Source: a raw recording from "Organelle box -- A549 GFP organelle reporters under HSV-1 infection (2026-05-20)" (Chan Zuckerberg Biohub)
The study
Live human lung adenocarcinoma cells (A549), each well carrying one GFP-tagged organelle marker, are left uninfected or infected with mCherry-tagged herpes simplex virus 1 at MOI 3 and filmed on a spinning-disk confocal.

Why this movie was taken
It is one field of the uninfected control, well A5, for comparison with infected well B5. No virus was added here. Top left: GFP-tagged RPL36, a ribosome marker, as a maximum projection that may not span the cells' whole depth. Top right: label-free phase computed from brightfield, one plane. Bottom left: the channel for the virus's mCherry, which would fill infected cells, one plane. Bottom right: Hoechst (DNA), one plane. There are 8 frames, at 0, 3, 6, 9, 12, 15, 18 and 21 h after virus was added to the infected wells; cells can move, divide or detach unseen between them. Scale 0.349 µm per pixel. Fluorescence is reduced in size and shown at fixed contrast with gamma 0.7; the brightest parts can saturate. Bleaching, drift and focus are not corrected. Fields of one well may overlap and are not independent replicates. The field was not chosen for any event.

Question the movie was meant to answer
Without virus, what do the ribosome marker, cell outlines and nuclei look like over 21 h, and does anything change?

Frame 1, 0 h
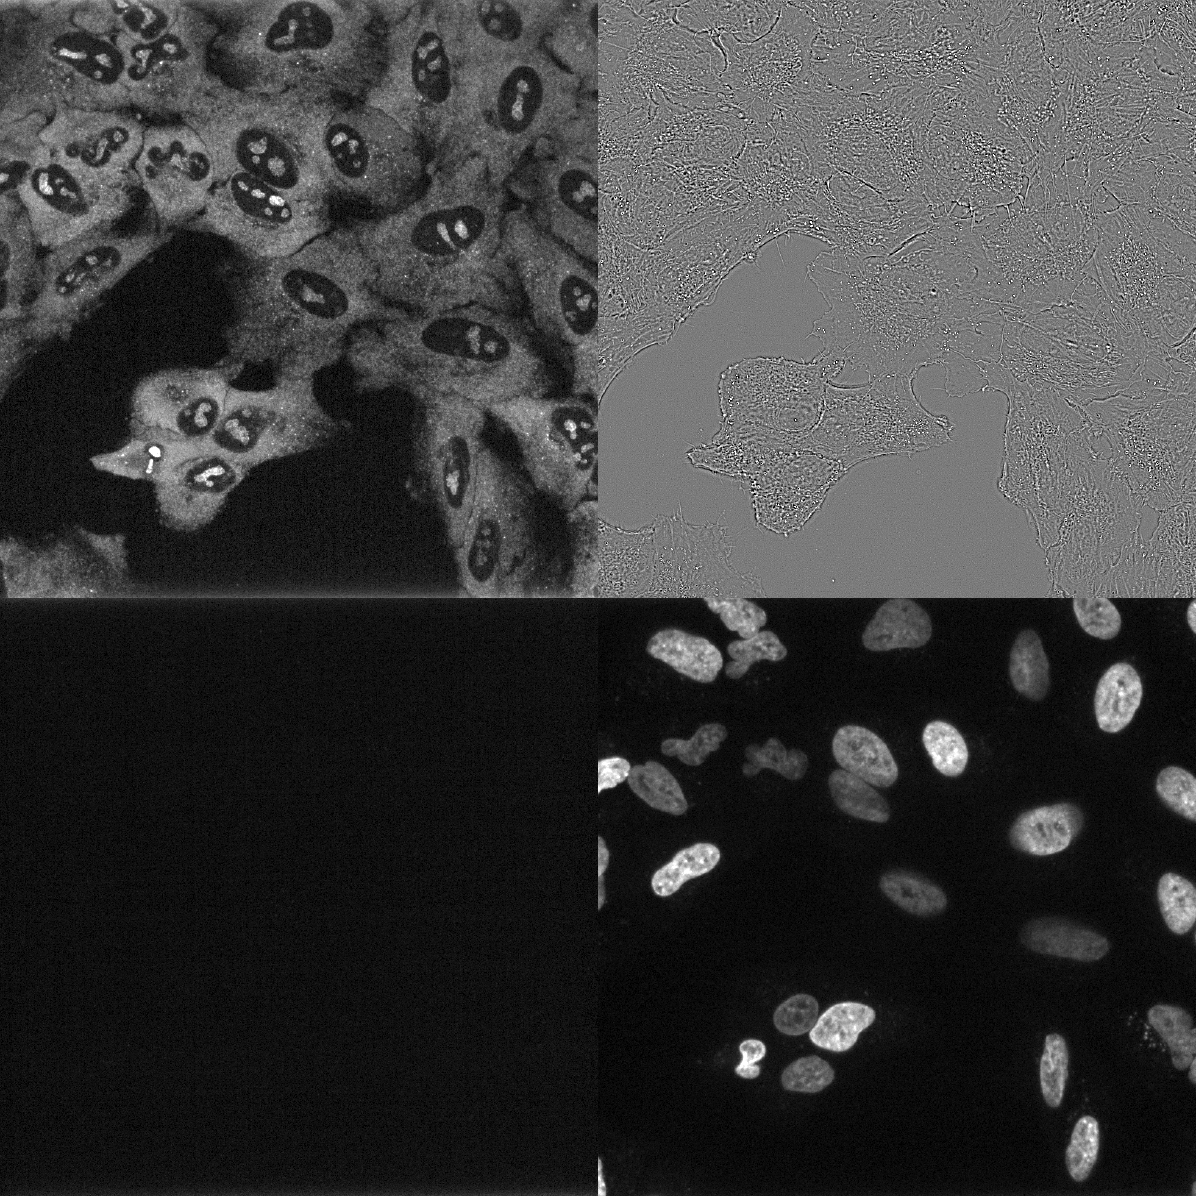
These A549 cells are running ordinary ribosome production, and RPL36-GFP marks both ends of it. RPL36 is a protein of the large ribosomal subunit. From other work, it is made in the cytoplasm, imported into the nucleus, built onto precursor rRNA in the nucleolus and exported within the pre-60S subunit. The marker fits that route: it fills the cytoplasm, where mature ribosomes translate, and concentrates in one to several nucleoli per nucleus, while the nucleoplasm between stays dark, as expected if subunits pass through it quickly. Some Hoechst-poor holes match these nucleoli.

In other studies, HSV-1 reshapes nucleoli, pushes host chromatin aside and rounds cells up; this uninfected well shows what the cells do without it. The mCherry channel is empty, as it should be.

The cells are spread and adherent, forming a nearly continuous sheet around open ground that holds a four-nucleus island. No mitotic figures are visible. Most nuclei are smooth ovals, but several are lobed, so irregular nuclei here cannot be blamed on virus. One island cell has a small, pinched, Hoechst-bright nucleus with compact, intense RPL36, probably a stressed or dying cell. Hoechst brightness varies between nuclei, which could reflect DNA content, dye uptake or height relative to the single plane.

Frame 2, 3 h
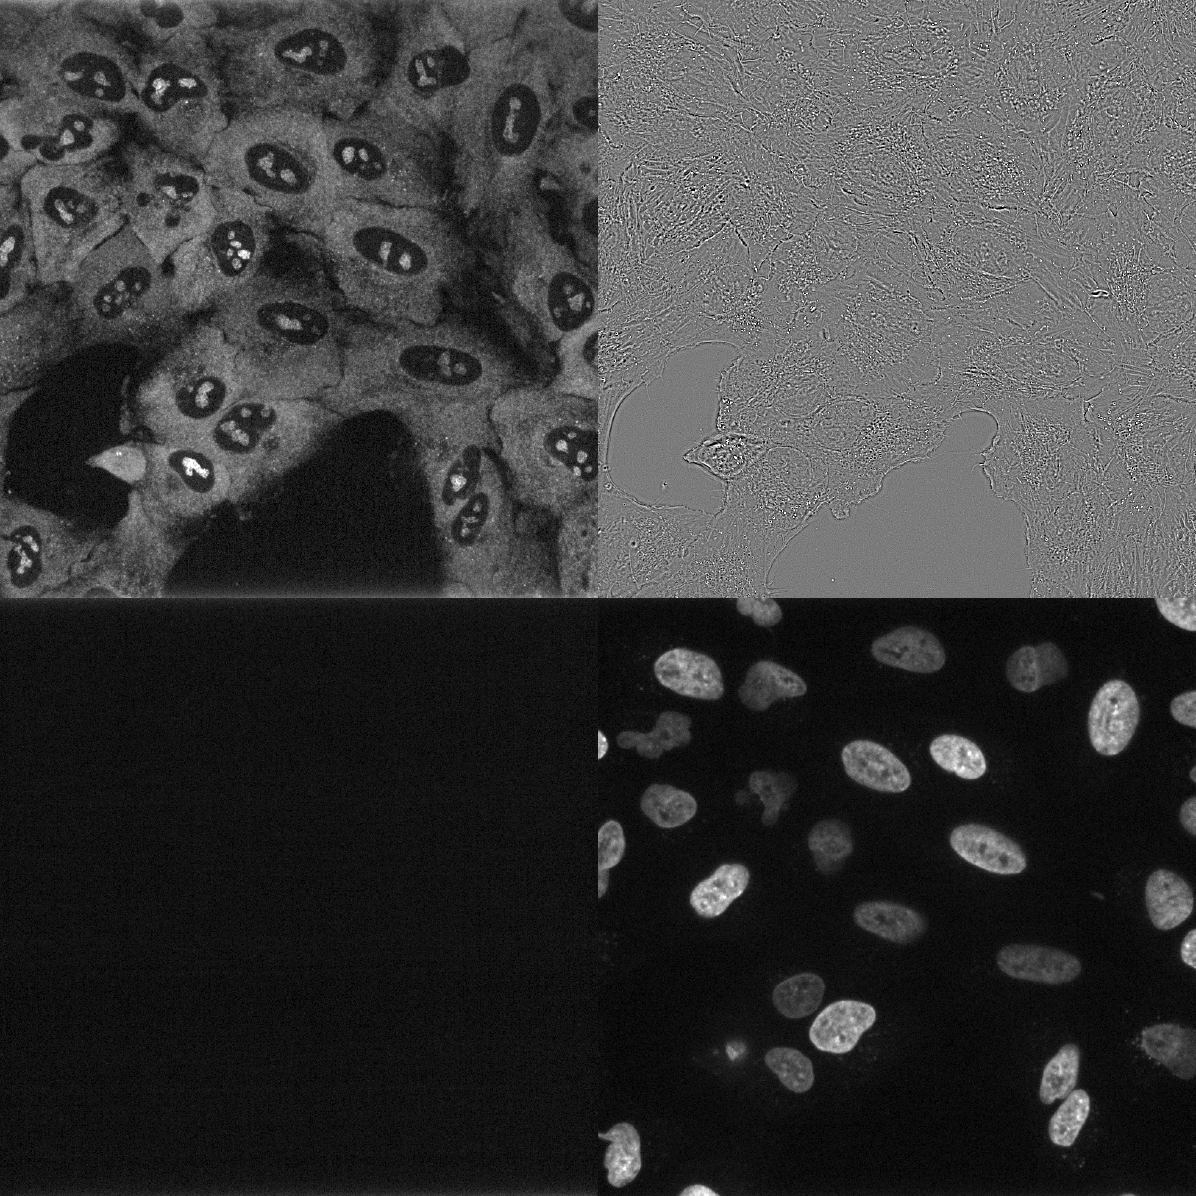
The sheet is closing its open ground by cell spreading and migration. The island's cells have flattened and joined the sheet above and cells advancing from below, splitting the open ground into two smaller gaps. No mitotic figures are visible at either time, so spreading and movement can account for the closure, though a division completed in between would be missed. The smooth, inward-curving margins of the gaps suggest cortical tension, probably actomyosin; actin is not labelled here.

The stressed island cell has worsened. Its body has shrunk to a compact, phase-contrasted spindle, its two-lobed Hoechst-bright nucleus is reduced to a small, dim remnant, and RPL36 no longer outlines a dark nucleus with nucleoli. This fits nuclear collapse in a dying cell, although part of its DNA may lie outside the Hoechst plane. No virus is involved, so this is background death.

Elsewhere nuclei have shifted and turned with their cells, while RPL36 still marks distinct nucleoli, so ribosome assembly looks undisturbed.

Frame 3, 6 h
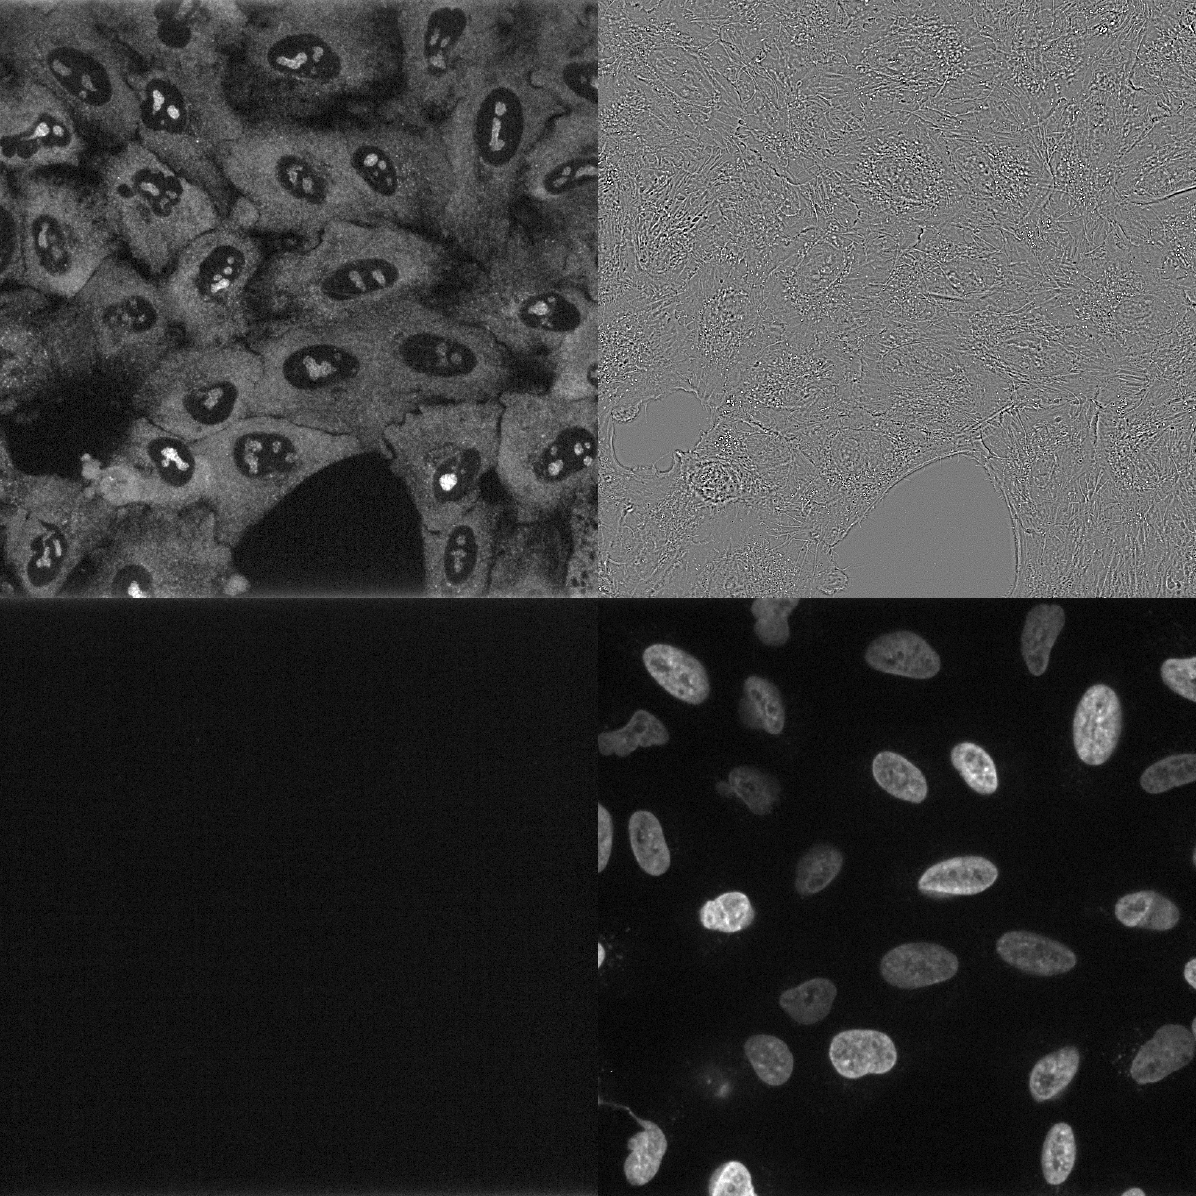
The cells keep closing the open ground, led by thin sheets rather than ribosome-rich cell bodies. Phase edges have moved well into both gaps, but at the left one much of the newly covered ground is nearly dark for RPL36, as expected of flat lamellae that hold little cytoplasm. No mitotic figures are visible.

The dying cell has rounded into a granular body with RPL36-positive blebs, and its Hoechst is now dim specks. This looks like late apoptosis, though no caspase marker confirms it.

Living nuclei are being deformed, probably by the pull and crowding of moving neighbours. A nucleus in the left half of the sheet has become compact and creased, while a seamed one near the top now looks elongated and smooth, if it is the same nucleus. The lower-left cell's nucleus trails a thin Hoechst thread, perhaps a stretched lobe or a chromatin bridge from an earlier division. Nucleoli remain distinct throughout.

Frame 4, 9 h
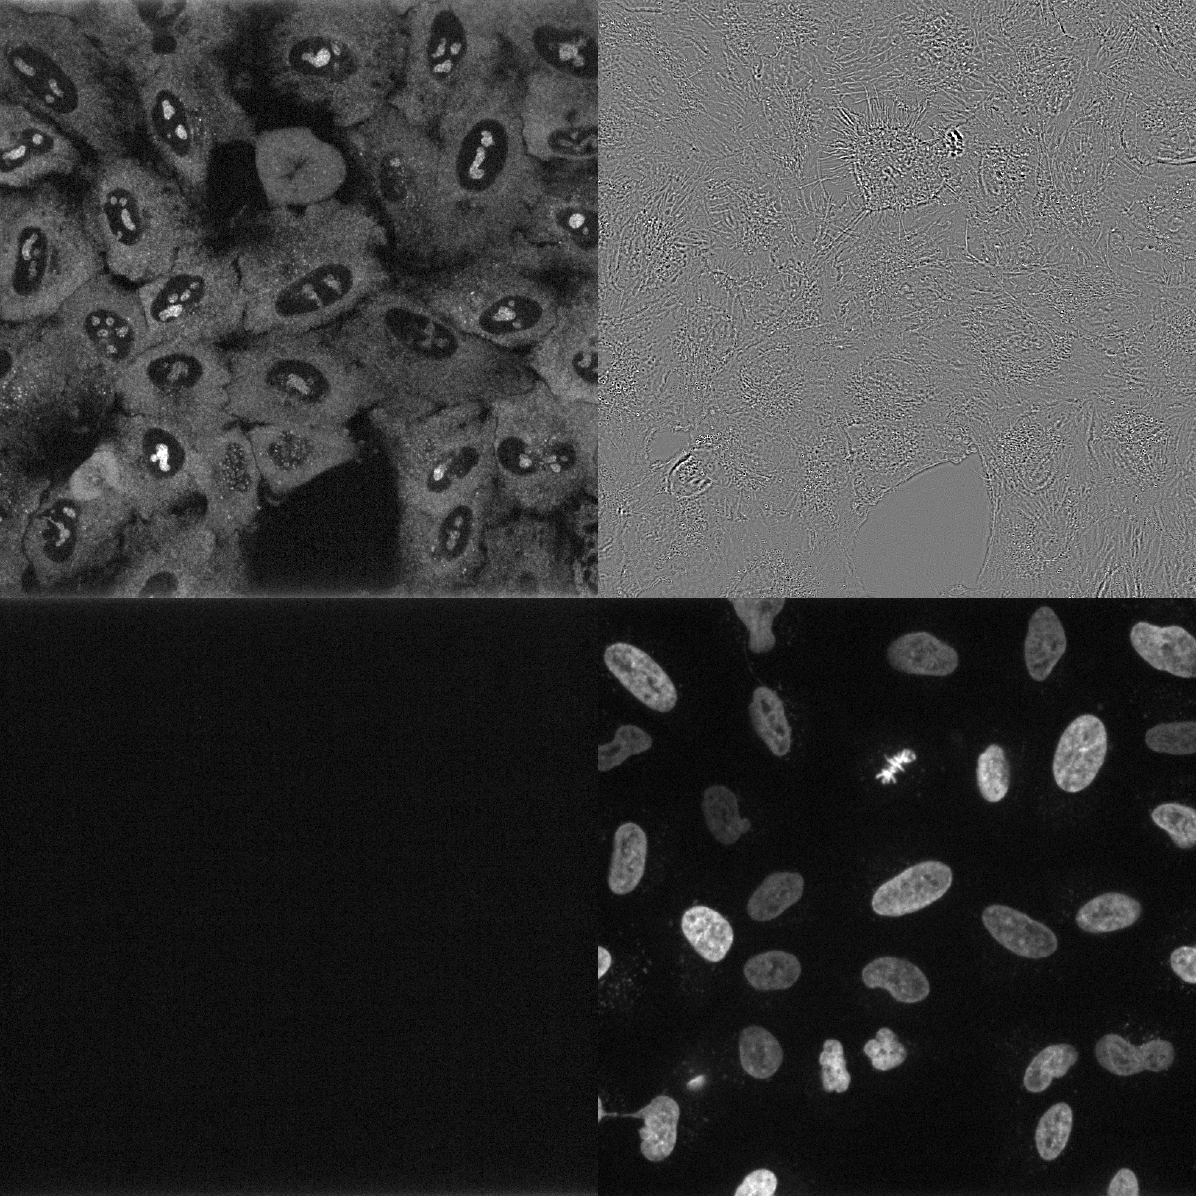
The sheet is proliferating as well as spreading, and the divisions bring the first loss of nucleoli in living cells. In the upper middle, a cell has rounded up in late prometaphase or metaphase, its chromosomes in an edge-on plate with projecting arms. Its RPL36 is diffuse, with no nucleoli and a faint dark band at the plate. From other work, mitotic Cdk1 shuts off rRNA synthesis (PMC4449194) and nucleoli disassemble. Fibres still tether it as its body withdraws, exposing ground beside it.

At the remaining large gap, two small, lobed, Hoechst-bright nuclei replace one large nucleus: almost certainly daughters of an unseen division. Their RPL36 is split into many small foci, fitting nucleoli rebuilding in early G1.

The left gap is nearly covered. The dying cell's DNA is now one compact bright spot. The creased nucleus has smoothed, so that deformation was reversible. A faint Hoechst thread runs from the top nucleus to the nucleus below it, probably a chromatin bridge still joining two sisters.

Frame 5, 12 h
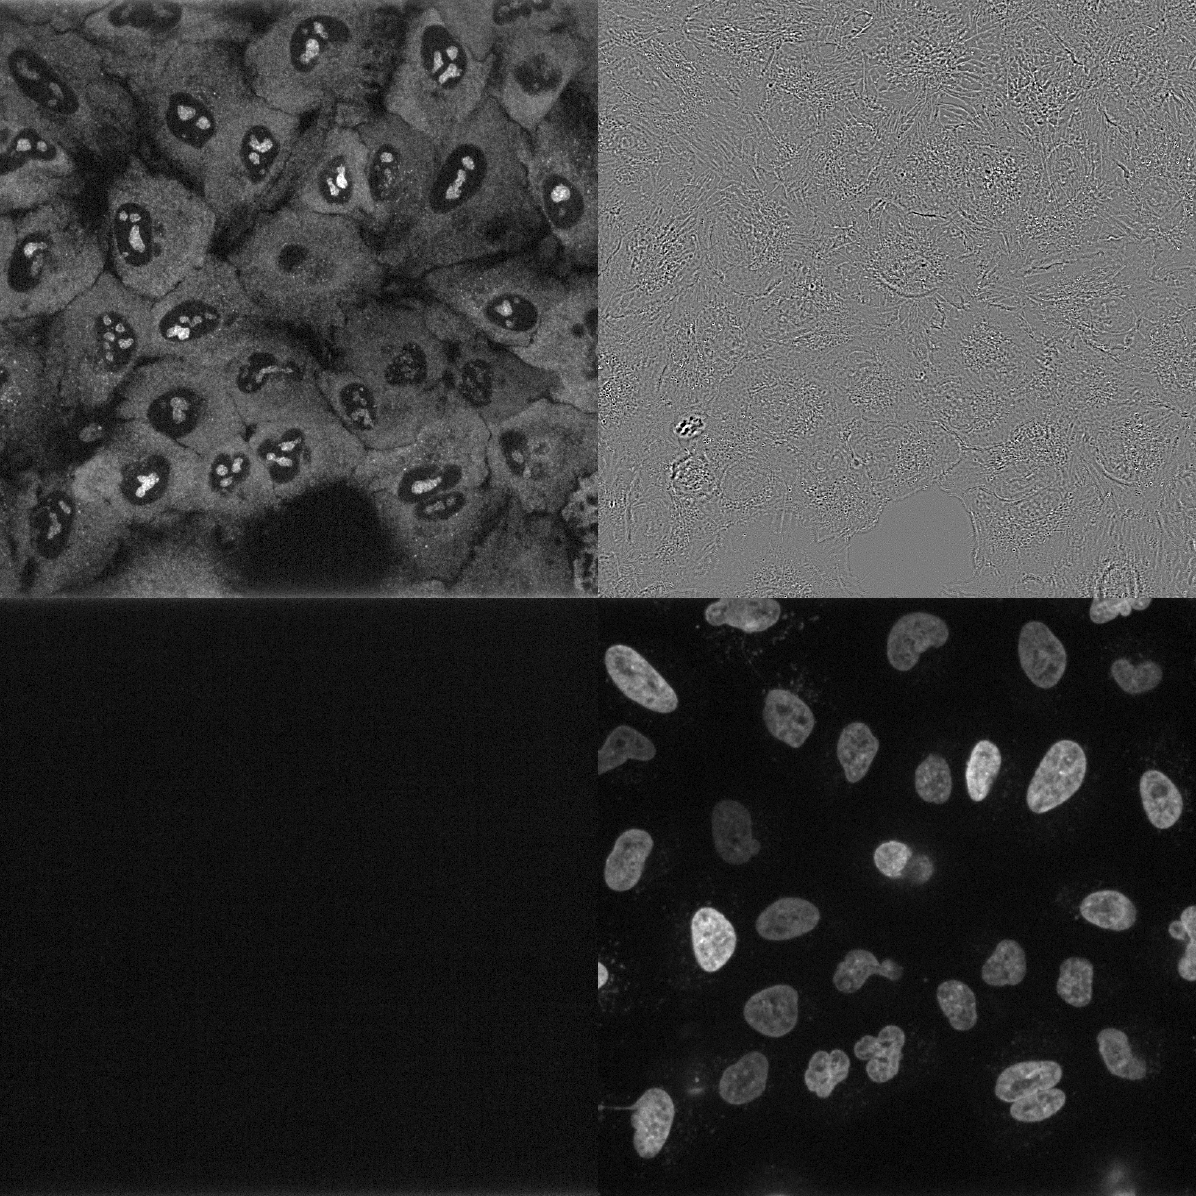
The mitotic cell has finished dividing and its daughters are already making ribosomes again. Two smaller nuclei, about 29 µm apart, lie on either side of the former plate, each with compact, bright RPL36 nucleoli, so nucleoli disassembled and rebuilt within 3 h. The bodies have spread back into the sheet, covering the exposed ground.

Proliferation continues. In the centre right, one oval nucleus has been replaced by two smaller ones with matching fragmented nucleoli, probably newer daughters. Nearby, another single nucleus has given way to two, one with a Hoechst tail pointing past a tiny DNA dot toward the other, possibly sisters that segregated imperfectly. A small, round, bright nucleus with a blurred partner and almost no nucleolus may be a just-divided pair, but I cannot exclude one contracted, lobed nucleus. At the lower edge a cell has rounded with its DNA blurred out of plane, possibly in mitosis.

In the upper right, a small kidney-shaped nucleus lacks bright nucleoli although its chromatin is not condensed, so something other than mitosis may be lowering ribosome assembly there.

The daughters by the gap remain lobed while their many RPL36 foci have become fewer, larger nucleoli, consistent with fusion in G1. The left gap has closed and the other keeps shrinking. Both chromatin threads persist, the top one very faint but still reaching the nucleus below.

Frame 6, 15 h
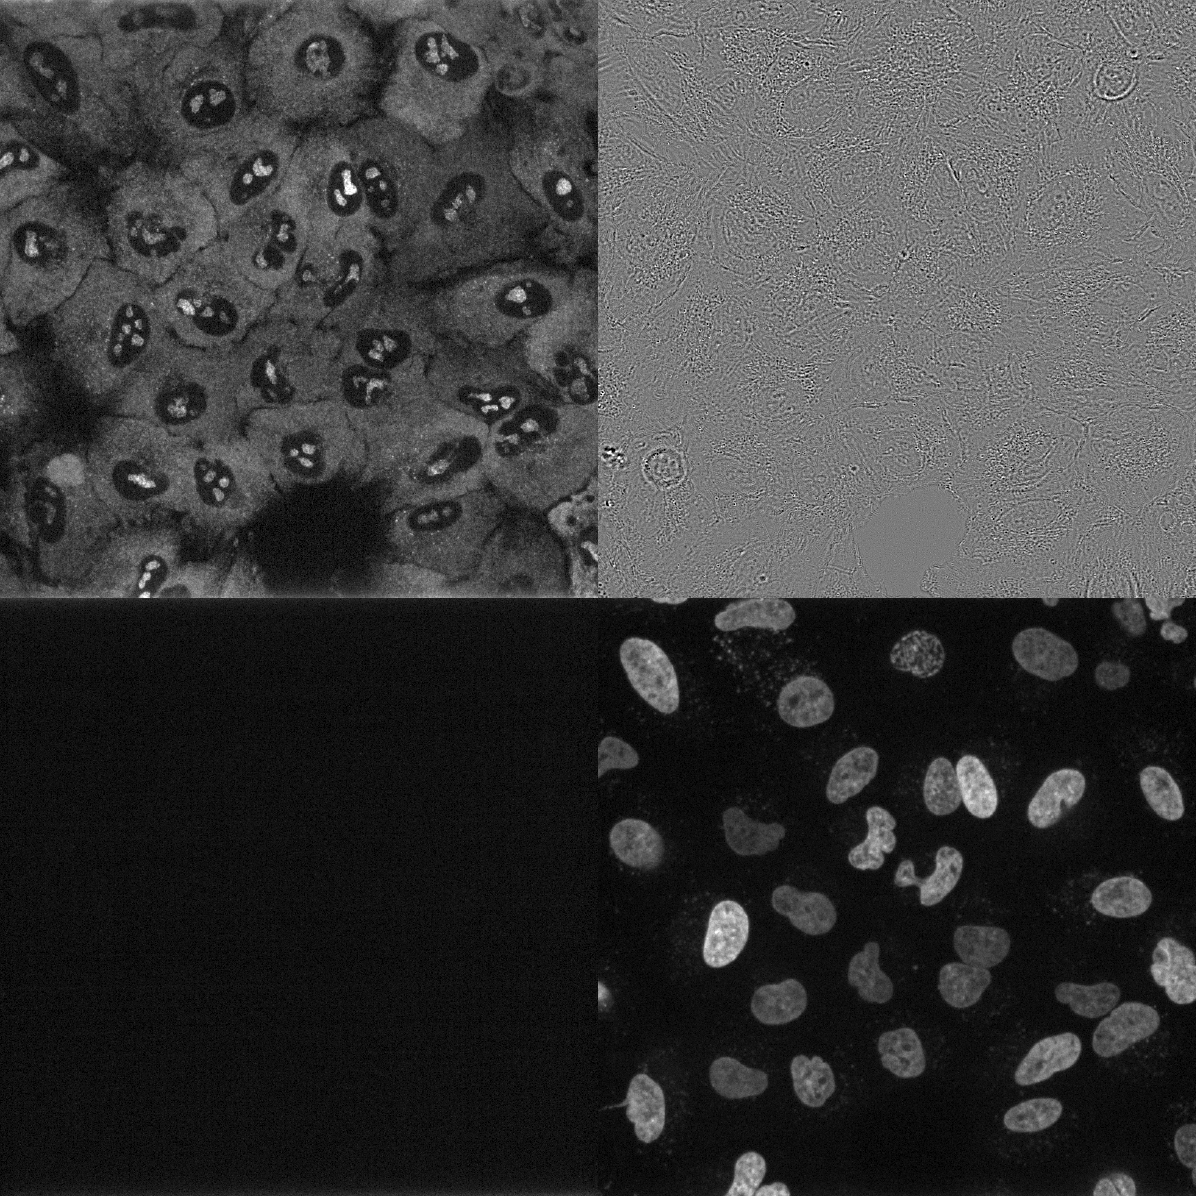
The sheet is still cycling, and this frame catches a cell entering mitosis. In the upper middle, a formerly kidney-shaped nucleus has become round and its Hoechst is grainy throughout, which fits chromatin condensing in prophase. One paler, rounded nucleolus remains and the rest of the nucleus is still dark for RPL36. Condensation therefore comes before full nucleolar loss, while the envelope still keeps cytoplasmic ribosomes out. In chicken cells it already leaks small reporter proteins early in prophase (PMC8823707), so a dark nucleoplasm does not prove it fully intact.

The ambiguous bright pair at 12 h is now two separate, lobed nuclei with several RPL36 nucleoli each, so they were daughters then or a cell that divided since. One has a side lobe on a thin neck. Of the older daughters by the gap, one has smoothed, so postmitotic lobing can resolve. In the centre right, fragmented nucleoli have consolidated into brighter bodies, supporting G1 fusion.

In the upper right, a rounded cell has a small, dim nucleus. It is probably the 12 h cell without bright nucleoli, and possibly a second spontaneous death. At lower left, the island cell's corpse remains as a round RPL36-filled body, its Hoechst remnant no longer visible in this plane. The top chromatin thread is no longer visible; Hoechst specks fill the space between those nuclei. The gap shrinks by about a fifth.

